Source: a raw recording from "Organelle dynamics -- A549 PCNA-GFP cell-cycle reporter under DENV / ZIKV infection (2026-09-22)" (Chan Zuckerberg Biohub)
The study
Live A549 human lung adenocarcinoma cells, endogenously tagged with PCNA-GFP (a reporter of S-phase DNA replication foci), were left uninfected or infected with Dengue or Zika virus at MOI 5 (70,000 cells seeded per well). They were imaged in 3D on the mantis correlative label-free and light-sheet microscope.

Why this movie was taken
It is one of 28 fields of the Zika condition (well C4), in a collection that also has 28 uninfected (C2) and 28 Dengue (C3) fields, made to follow cells and their cell cycle under infection. It was not chosen for what it shows and may be uneventful. Left panel: PCNA fluorescence (white), a projection that may not span the cells' whole depth, reduced in size, gamma 0.55, fixed contrast; the brightest parts can saturate. Right panel: label-free phase of the same field, one plane. 91 frames, 30 min apart, from 3 to 48 h after infection; 0.227 µm per pixel. Virus was added before filming. No channel reports which cells are infected. Bleaching, drift and focus are uncorrected. Fields of one well can overlap, so they are not independent replicates.

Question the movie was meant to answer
How do PCNA signal, cell number, shape and division behave over time in a Zika-exposed well, and does this differ from the uninfected and Dengue wells?

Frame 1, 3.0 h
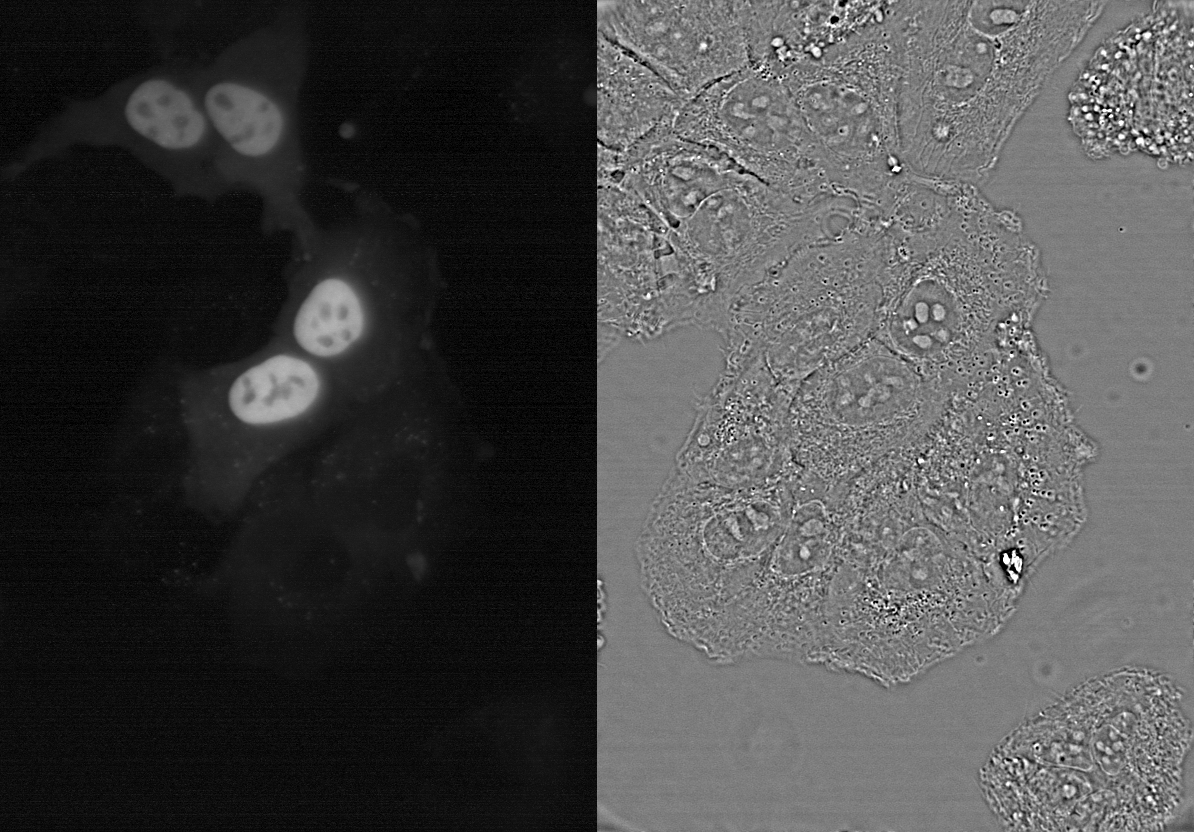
These A549 cells are lung epithelial tumour cells growing as a flat, cohesive island with spread, ruffled margins beside open substrate where they could still expand. PCNA is the sliding clamp that tethers DNA polymerases to replicating DNA. Tagged at its own gene, it is normally diffuse in the nucleus in G1 and G2, gathers into foci during S phase, and spreads through the cell when the nuclear envelope breaks down in mitosis. The movie asks whether that cycle, and the cells' survival, change after Zika exposure. Zika replicates on ER membranes in the cytoplasm, and at 3 h it is probably still in entry or first translation.

Only four nuclei carry strong PCNA, although phase shows many more nuclei, so most cells here probably lack detectable tag; a non-cycling state is a less likely explanation for so sharp a difference. In all four, PCNA is smooth and excluded from the nucleoli, with no clear foci, which fits G1 or G2, though fine early-S foci could be blurred. The central pair is brighter than the upper pair, perhaps from differences in expression or cycle stage. No cell is visibly in mitosis. Most cells look well spread; one isolated cell at the upper right is packed with refractile granules and may be stressed, but infection cannot be inferred from that.

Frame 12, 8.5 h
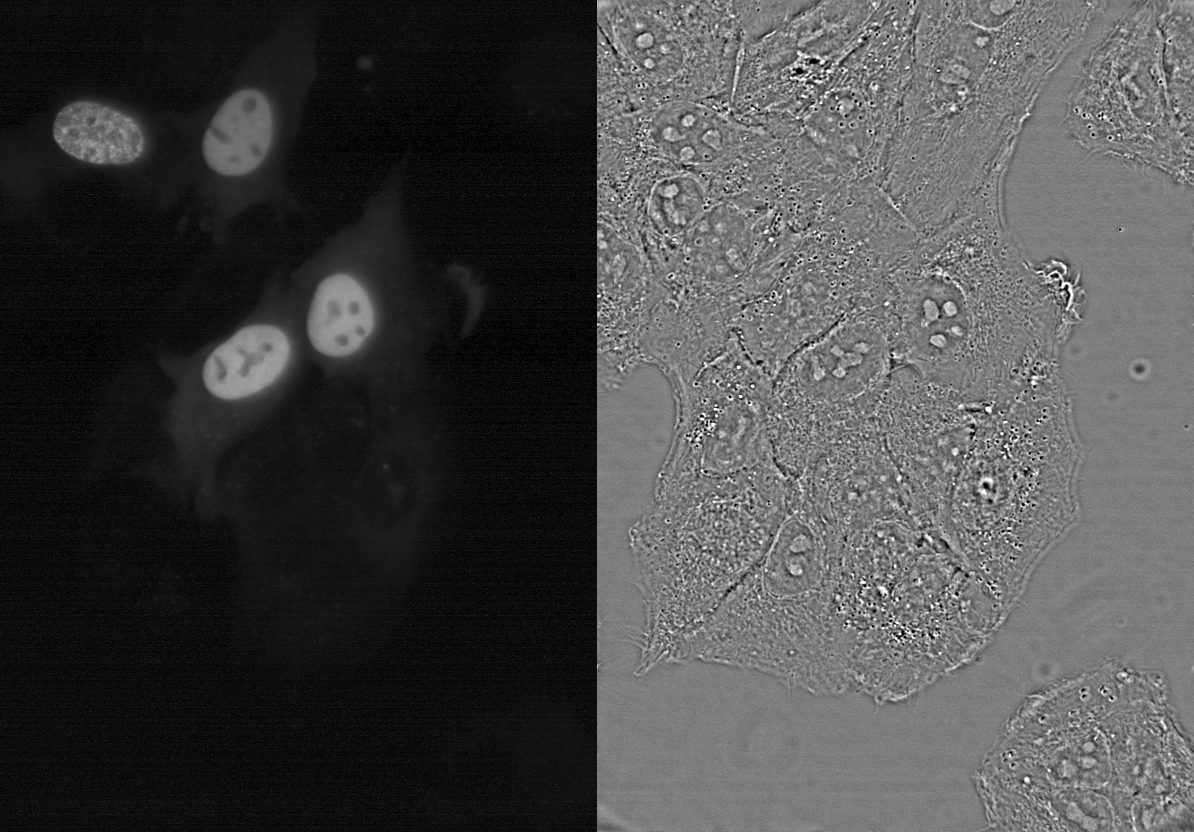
The upper-left labelled cell has entered S phase. PCNA was smooth in its nucleus at 3 h, but by 3.5 h it had gathered into bright clusters, as clamps loaded onto newly fired replication forks. This places the cell in late G1 at the start. The clusters then became finer and more widespread, reaching the nuclear rim by 8.5 h while still sparing the nucleoli. That probably marks a shift from early-replicating, gene-rich interior chromatin toward later, peripheral domains, so replication is progressing rather than stalled. Its similar neighbour, perhaps a sister, stays smooth as the two nuclei move apart, so they are not synchronous. The central pair also stays smooth, in G1 or G2.

The island keeps remodelling its edge, with a ruffle on its right margin and a drawn-out corner at lower left; no division or death is evident. The granular upper-right cell now looks flatter and less refractile, weakening my suggestion of lasting stress. Nothing here yet points to a Zika effect.

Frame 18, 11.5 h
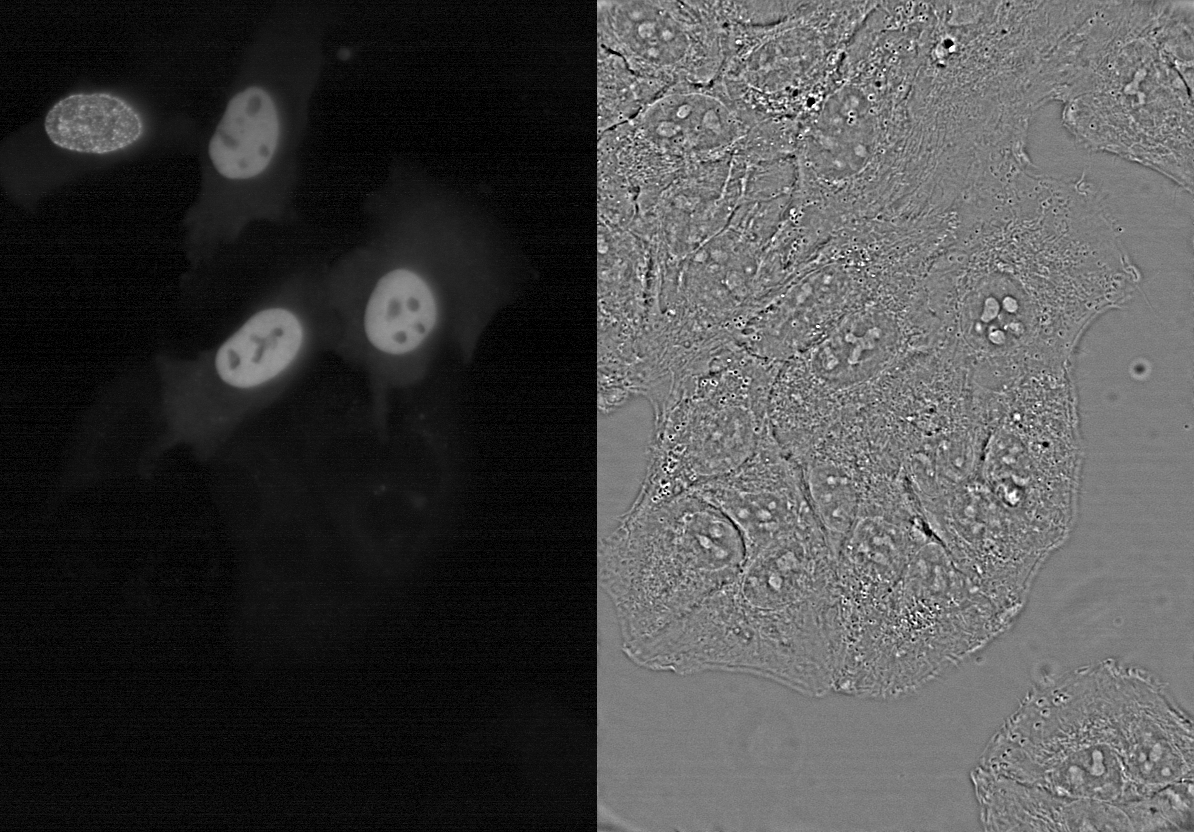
Two cells without detectable PCNA tag divide almost together. Both round up in the lower half of the island at 9.0 h. The left one already forms two joined lobes with bar-like chromosome masses, consistent with anaphase or telophase, and the right one is also a tight pair. By 9.5 h both pairs have flattened, and each site later holds two nuclei with visible nucleoli, so the daughters have re-entered interphase. This strengthens the view that untagged cells here are cycling. It also shows that the well permits rapid mitosis, though we cannot tell whether these cells are infected.

The upper-left labelled cell is still replicating about 8 h after S phase became visible. PCNA foci now line its nuclear rim, which fits mid-S copying of peripheral heterochromatin. The other three labelled nuclei stay smooth. The right central cell withdraws its upper tail and spreads a broad lamella outward, while the island's edge advances to meet the upper-right cell, probably by lamellipodial crawling.

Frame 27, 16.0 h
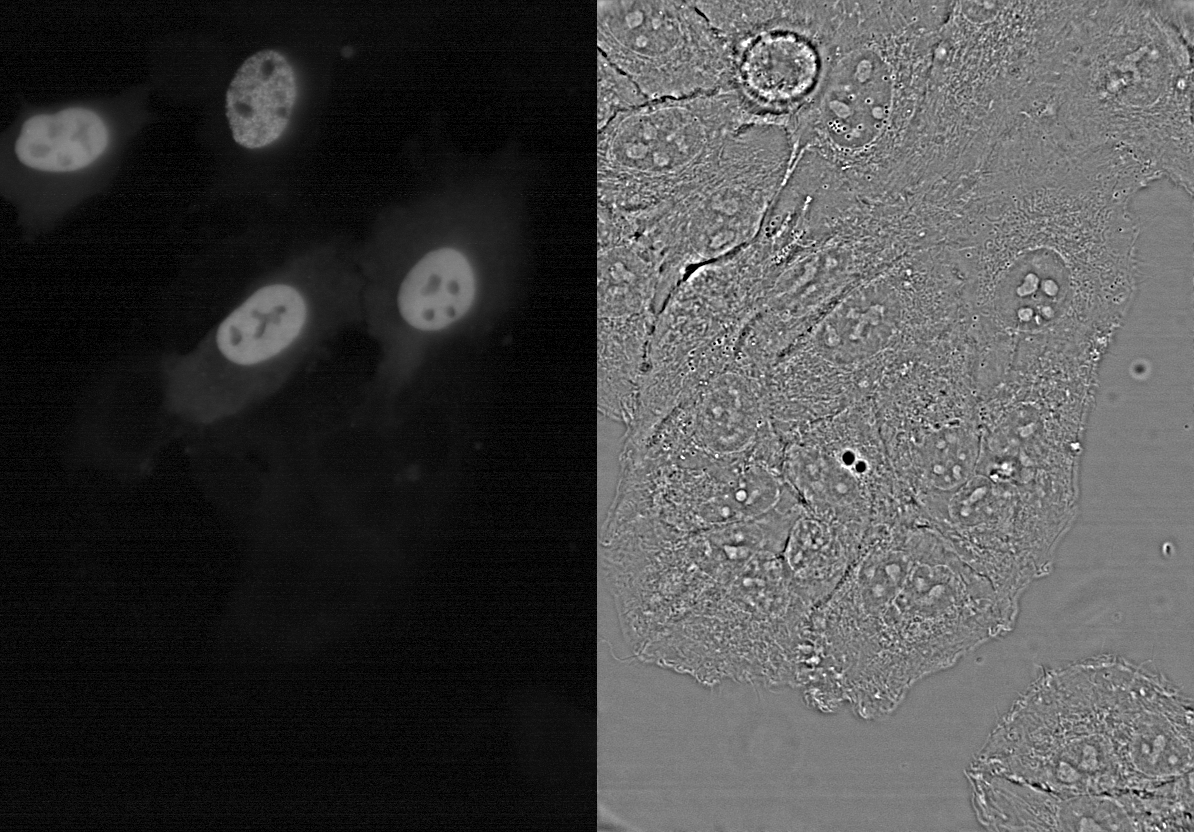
The upper-left labelled cell completes DNA replication and enters G2. Its PCNA foci coarsen from 12.5 to 13.0 h into a few large, intense clusters by 14.5 h, as expected when late S copies compact heterochromatin. At 15.0 h only a few spots remain in an otherwise smooth nucleus, and by 15.5 h even these are gone, so the clamps have come off finished DNA. Its visible S phase lasted about 11 to 11.5 h and ran through early, middle and late patterns without an obvious stall, though this cell's infection status is unknown.

Its neighbour now starts S phase: faint texture at 13.0 h becomes bright foci by 13.5 h, placing it in G1 until then. This roughly 10 h lag weakens my sister-cell suggestion. The central pair stays smooth; 13 h without foci or mitosis favours long G1, but G2 arrest remains possible.

Untagged cells are still cycling. Near the island's lower left, one nucleus loses its nucleoli and condenses by 15.0 h, the cell draws in at 15.5 h, and two small nuclei stand there by 16.0 h. Between the two upper labelled cells, another untagged cell has rounded up by 16.0 h, probably entering mitosis, although detachment or death is not excluded.

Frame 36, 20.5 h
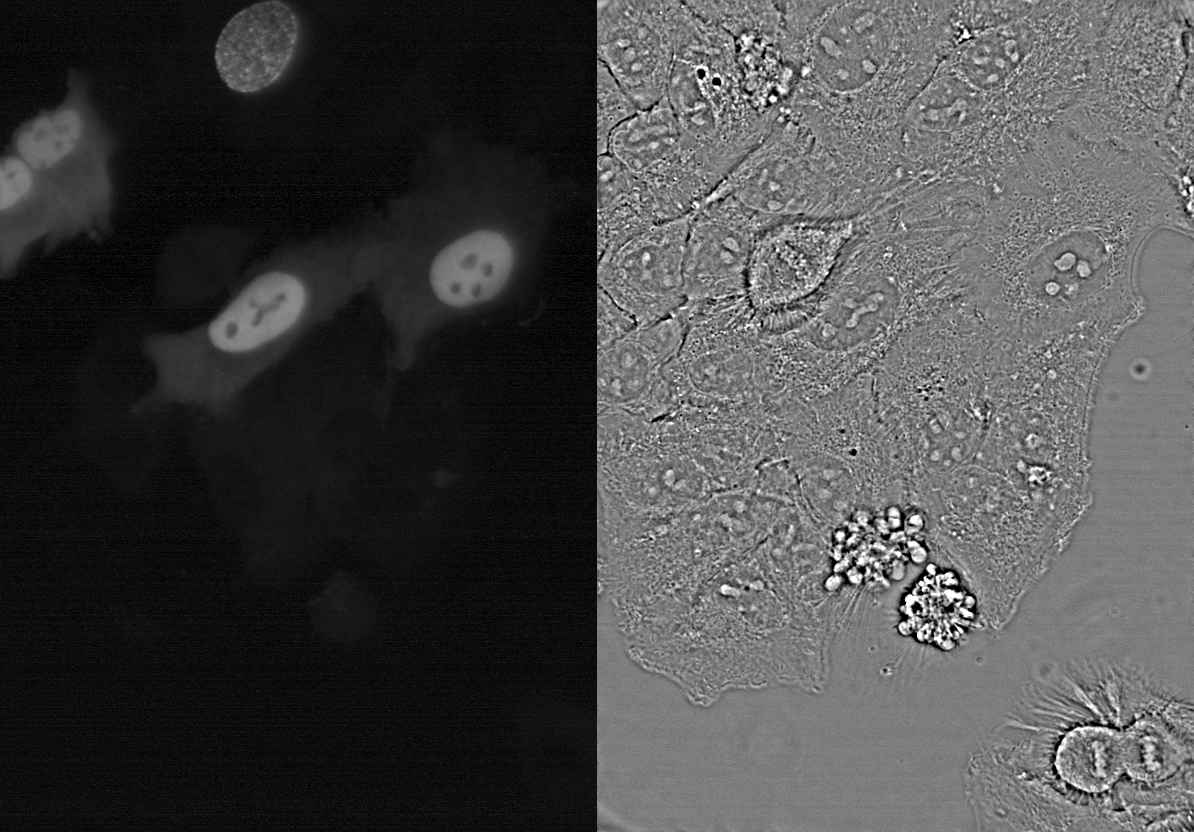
The upper-left labelled cell completes its cycle: its nucleus is intact at 16.0 h, PCNA fills the whole cell by 16.5 h as the nuclear envelope breaks down, and two rounded lobes stand there by 17.0 h. Its G2 was therefore no longer than about 1.5 h. The daughters bleb, respread and reimport PCNA into smooth nuclei, consistent with early G1. Its neighbour is still in S phase, with foci now finer and reaching the rim, while the central pair stays smooth.

Untagged cells also keep dividing. An upper cell rounds and blebs, then yields two flat nuclei. A cell on the island's left rounds with a band of chromosomes at 18.0 h, and a central one does so at 20.5 h, while in the lower-right island a cell flat at 20.0 h is a cleaving pair with chromosome bars by 20.5 h.

At the island's lower edge, two neighbours contract into clusters of refractile blebs within about 1 h, probably apoptosis, although vigorous mitotic blebbing remains possible. The cell rounded at 16.0 h blebs violently by 16.5 h. It leaves a blebbed remnant beside a flat, nucleated cell that carries similar dark inclusions, so it may have divided with one product dying, although simple death is not excluded. Without an infection marker, no loss can be attributed to Zika.

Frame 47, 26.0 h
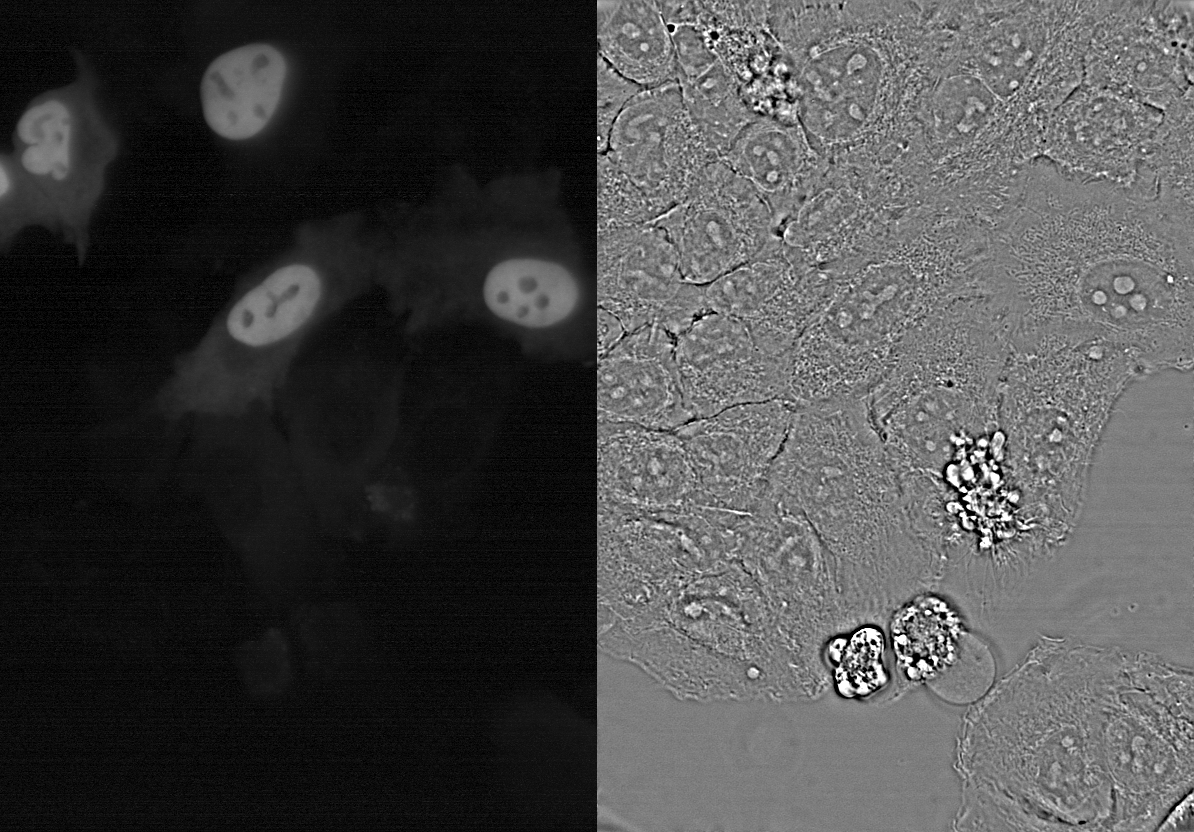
The upper labelled cell finishes copying its genome and passes into G2. Its PCNA foci coarsen into bright late-S clusters by 24.0 to 24.5 h, and by 25.0 h the nucleus is smooth again, as the clamps unload from replicated DNA. Foci were visible for about 11 h, close to the first cell's S phase, so neither cell shows an obvious replication block. The first cell's daughters stay smooth, consistent with G1, though one nucleus is deeply folded. The central pair still shows no foci after 23 h, making prolonged G1 or arrest more likely, while the right cell remains motile.

Untagged divisions complete nearby. The central cell that held a chromosome band at 20.5 h is two bleb-rimmed daughters by 21.0 h, and a cell at the upper right rounds at 21.0 h and respreads as two by 22.5 h. The lower-right dividing pair also returns to interphase.

The two blebbed cells at the island edge never respread or yield daughters, unlike these mitotic cells, which strengthens the case for apoptosis; by 26.0 h one carries a large clear membrane blister, probably secondary necrosis. A third cell nearby contracts into blebs between 25.0 and 25.5 h, probably also dying. Death is accumulating beside normal cycling, but Zika's role cannot be judged from this field alone.

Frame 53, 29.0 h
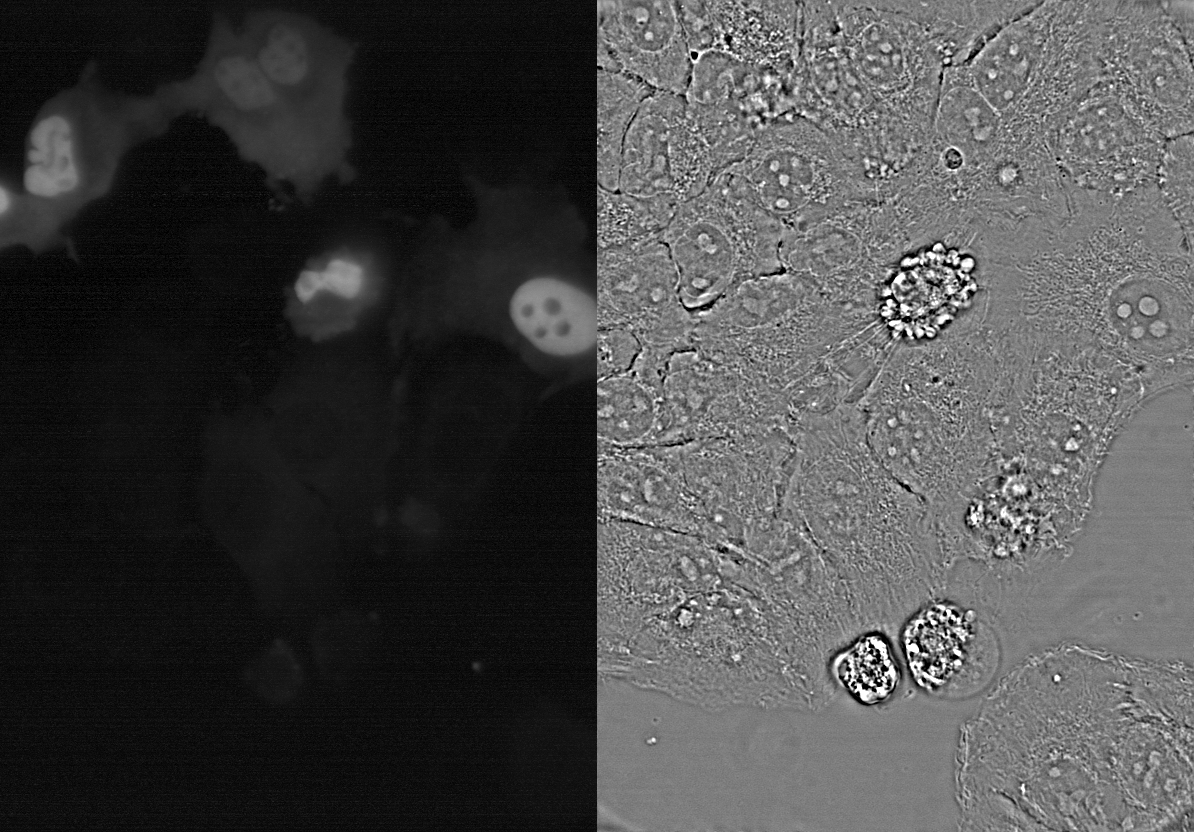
The left central cell dies abruptly, probably by apoptosis, without ever having shown S phase. It is spread and its nucleus is intact at 28.5 h. By 29.0 h it has collapsed into a blebbed body trailing retraction fibres, with PCNA compacted into bright, irregular nuclear lumps. In mitosis PCNA would spread through the cytoplasm, so this pattern favours caspase-driven contraction and chromatin collapse. Its 25 h without foci may have been an arrest before death, but the cause, including Zika, remains unknown. The right central nucleus stays smooth.

Meanwhile the upper labelled cell divides: its nucleus is intact at 27.0 h, PCNA is diffuse through a rounded cell by 27.5 h, a cleft parts two blebbing lobes at 28.0 h, and the cell has respread with two nuclei by 28.5 h. Its G2 thus lasted roughly 2 to 2.5 h. Both nuclei are still dim against PCNA-rich cytoplasm, consistent with incomplete reimport in early G1. The cleft shows that a furrow formed, but the nuclei lie close and no boundary shows between them after respreading, so complete separation is not yet certain.

The third blebbed cell loses refractility and breaks down without respreading, supporting death.

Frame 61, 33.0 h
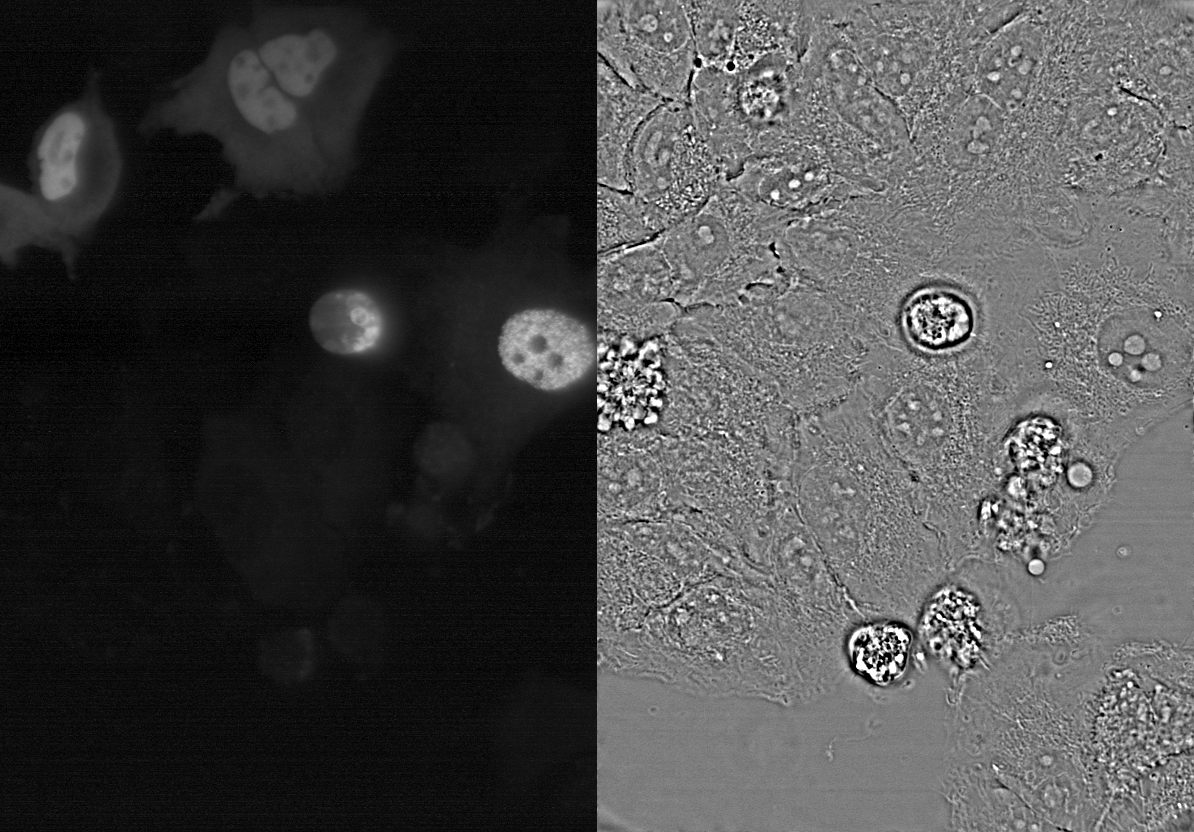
The right central cell enters S phase after at least 27 h without foci. Its smooth PCNA becomes finely textured by 30.5 h and gathers into many bright foci by 31.0 h, which become finer and denser by 33.0 h as replication spreads through the nucleus. It was therefore in a long G1, not a G2 or permanent arrest.

Its dead neighbour confirms apoptosis: by 29.5 h PCNA sits in several round bodies, consistent with nuclear fragmentation, and by 30.5 h the corpse is a compact sphere, with PCNA later concentrated on one side. Beside the earlier third corpse, another untagged cell has collapsed into blebs by 30.5 h and later bears clear blisters, so it too is probably dying. A cell at the left edge blebs abruptly by 33.0 h, more like these deaths than like a mitosis.

Division has not stopped, however: in the lower-right island an untagged cell is a cleaving pair at 31.5 h, and two granular daughters respread from 32.0 h. The upper divided cell has reimported PCNA. Its two nuclei still abut and no boundary between daughters is resolved, so close sisters and a binucleate cell both remain possible. The continued deaths still cannot be assigned to Zika.

